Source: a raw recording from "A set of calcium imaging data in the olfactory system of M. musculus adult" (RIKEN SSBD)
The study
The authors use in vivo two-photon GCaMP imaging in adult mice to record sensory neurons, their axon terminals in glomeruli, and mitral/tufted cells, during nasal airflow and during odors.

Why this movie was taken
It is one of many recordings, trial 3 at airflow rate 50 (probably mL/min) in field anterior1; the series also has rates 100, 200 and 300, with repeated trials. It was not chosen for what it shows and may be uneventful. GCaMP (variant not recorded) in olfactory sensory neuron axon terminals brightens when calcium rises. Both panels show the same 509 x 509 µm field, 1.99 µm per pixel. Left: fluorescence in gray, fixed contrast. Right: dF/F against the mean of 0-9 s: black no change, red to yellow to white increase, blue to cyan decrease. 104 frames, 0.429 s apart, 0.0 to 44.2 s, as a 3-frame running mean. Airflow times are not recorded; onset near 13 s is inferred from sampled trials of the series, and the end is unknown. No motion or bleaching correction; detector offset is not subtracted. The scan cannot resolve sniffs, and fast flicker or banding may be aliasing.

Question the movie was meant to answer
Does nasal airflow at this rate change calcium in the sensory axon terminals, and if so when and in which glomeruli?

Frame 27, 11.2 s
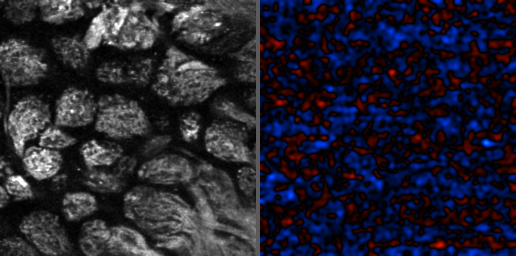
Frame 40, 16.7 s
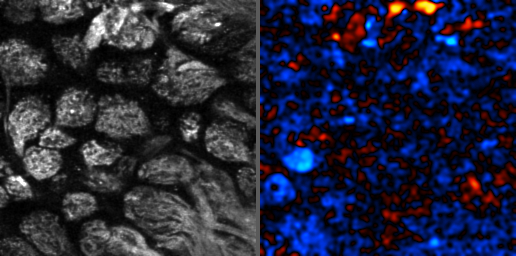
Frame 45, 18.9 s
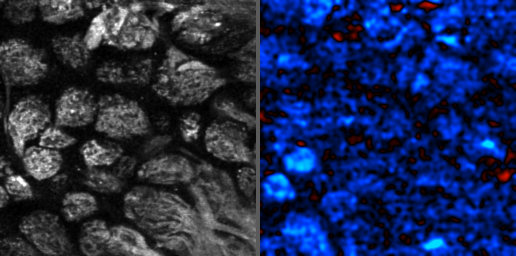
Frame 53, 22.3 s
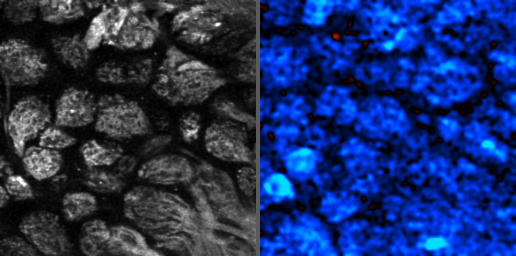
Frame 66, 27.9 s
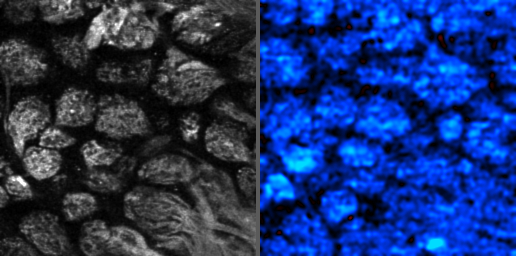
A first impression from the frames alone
Touching glomeruli change calcium in opposite directions. Seen: the small glomerulus brightens by 13.7 s and is strong at 15.0 s, while the round one beside it loses signal by 15.0 s and stays low after the gain ends. Each change fills its own outline, so simple sideways movement is a poor explanation. The notes say three other rate-50 trials repeat it. Inference: airflow may lower tonic, breathing-driven input to one receptor population while exciting another, or feedforward inhibition may act on one set of terminals. Excitation of sensory axons by airflow is known from other work; reproducible suppression beside it is less expected.

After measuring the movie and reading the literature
Airflow brightens one glomerulus, dims its neighbour
In all six recordings of one field in what is probably a single mouse, air flowing through the nose was followed within a second by a brighter calcium signal in one cluster of smell-nerve endings and a dimmer one in the cluster touching it; why the second dims is untested.

What cannot be tested comes first: there is no airflow-free recording, drug, soma imaging, stimulus trace or reference dye. The cause is therefore inference, and the sample is one field, probably one mouse.

Each glomerulus gathers axons of one receptor type, so neighbours can report different events in the nose. The claim was that at airflow onset a small glomerulus (A) gains signal while the round one touching it (B) loses it. This is seen in 6 of 6 movies. Against the seconds just before onset, A rises by 26-48% while B falls by 1-7% in the same frames; B then reaches -13 to -23% in frames 39-45. B's referenced drop exceeds every pre-onset pseudo-onset in 6 of 6.

Could processing have made it? The 3-frame mean blurs the order of A and B but cannot create opposite signs. The dF/F display divides by an early baseline, so I measured the gray panel. Display gamma and smoothing apply equally to both glomeruli. Displacement is 0.15 pixel or less. In the main movie the field fades by 10-14% late, so much of 'stays low' there is not B's own. A raised background at rate 300 makes referenced losses there larger than raw ones (-34 against -26 to -27%).

B and C fall in 6 of 6, H in 5 of 6. Late-window maps correlate 0.84-0.91 among five low-rate trials, but only 0.25-0.51 with rate 300, where excitation dominates. B's loss is deepest at 300, but 100 and 300 have one movie each. B's half-recovery (25-39 s) comes after A's main transient at low rates, and recovery relative to references is incomplete in all six, so some bleaching may contribute.

I favour withdrawal of tonic sensory drive (about 45%) over presynaptic inhibition in the bulb (28%) or trace odour (15%). Selectivity and persistence favour the first, but no direct test separates them. A small bottom structure falls late at 50/100 (5 of 5) but stays raised at 300 (1 of 1): a lead only.

The probable source, Iwata 2017, could not be read; its Figure 1D may plot this. The nearest opened paper, PMC7335155, notes inhibitory odour responses in the same terminals. Clean air suppressing output cells is also known. What remains as new is decreases timed to airflow, without a programmed odour, beside an excited touching glomerulus. This is a reliable observation with an open mechanism.

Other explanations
1. Presynaptic GABA-B/D2 inhibition in the bulb (about 28%). For: known at these terminals; B's fall starts within 0-2 frames of A's rise. Against: selective set; the loss outlasts visible excitation at low rates; PMC7335155 calls GABA-B reduction of these responses largely intraglomerular. Slow kinetics or excited glomeruli outside the field could rescue it. Needs drugs and soma imaging; not possible here.
2. Odour trace in the air line exciting A and suppressing tonic activity in B (about 15%). Odour-evoked suppression is known; air purity is not recorded. No test possible.
3. Blood flow, pH, focus or motion (about 10%). Against: displacement 0.15 px or less, opposite sign next door, confinement, repeat in 6 of 6. No reference dye, so focus and blood flow are unlikely rather than excluded.
4. Bleaching or field fading as the whole cause (about 2%). It explains much of the late loss in the main movie and perhaps the incomplete recovery, but not the drop at onset, which exceeds pseudo-onsets in 6 of 6.

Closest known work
Nearest opened: PMC7335155 (Zak et al. 2020; passages). Same: receptor-neuron terminals in mouse glomeruli, with inhibitory responses noted as easier to detect in glomeruli than in somata. Differs: odour stimuli under constant 100 mL/min airflow. Left as new: decreases timed to airflow without a programmed odour, beside an excited touching glomerulus.
PMC11021479 (passages): some receptor neurons decrease to odour mixtures; not airflow alone.
PMC3027679 (rat; passages): deodorized airflow and flow rate change mitral/tufted patterns, including suppressive ones; output cells, not terminals.
PMC6597857 (passages): some tufted and mitral cells suppressed by clean-air inhalation; output cells.
PMC8007577 (passages): respiratory drive attributed to pressure-sensitive receptor neurons; no glomerular imaging.
PMC9352350 (passages): no suppression of sensory glomeruli in the passages returned.
PMC3621990, PMC4826873 (abstracts only): odorants inhibit receptor neurons through PI3K.
Inagaki et al. 2020, 'Widespread inhibition, antagonism, and synergy in mouse olfactory sensory neurons in vivo': seen only as a citation, not opened.

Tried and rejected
Motion as cause: rejected. Field fading as whole cause: rejected, but it inflates the late raw loss in the main movie. Baseline brightness as selector: no correlation. Order of A and B: not resolvable. My earlier statement that H falls in every movie: narrowed, raw fall in 5 of 6. Full recovery of B: not seen relative to references. Against the 0-9 s baseline, raw early B is +1.5% in 50_2 and only -1.3 and -1.8% in 300_1 and 100_4. Automatic segmentation found only two regions below -3% in 6 of 6 (B and C) and split or merged others, so hand outlines gave the numbers. References themselves rise at rate 300, so referenced B (-34%) exceeds raw (-26 to -27%). Not run: rate 200 and more trials at 300 (limit of five movies).

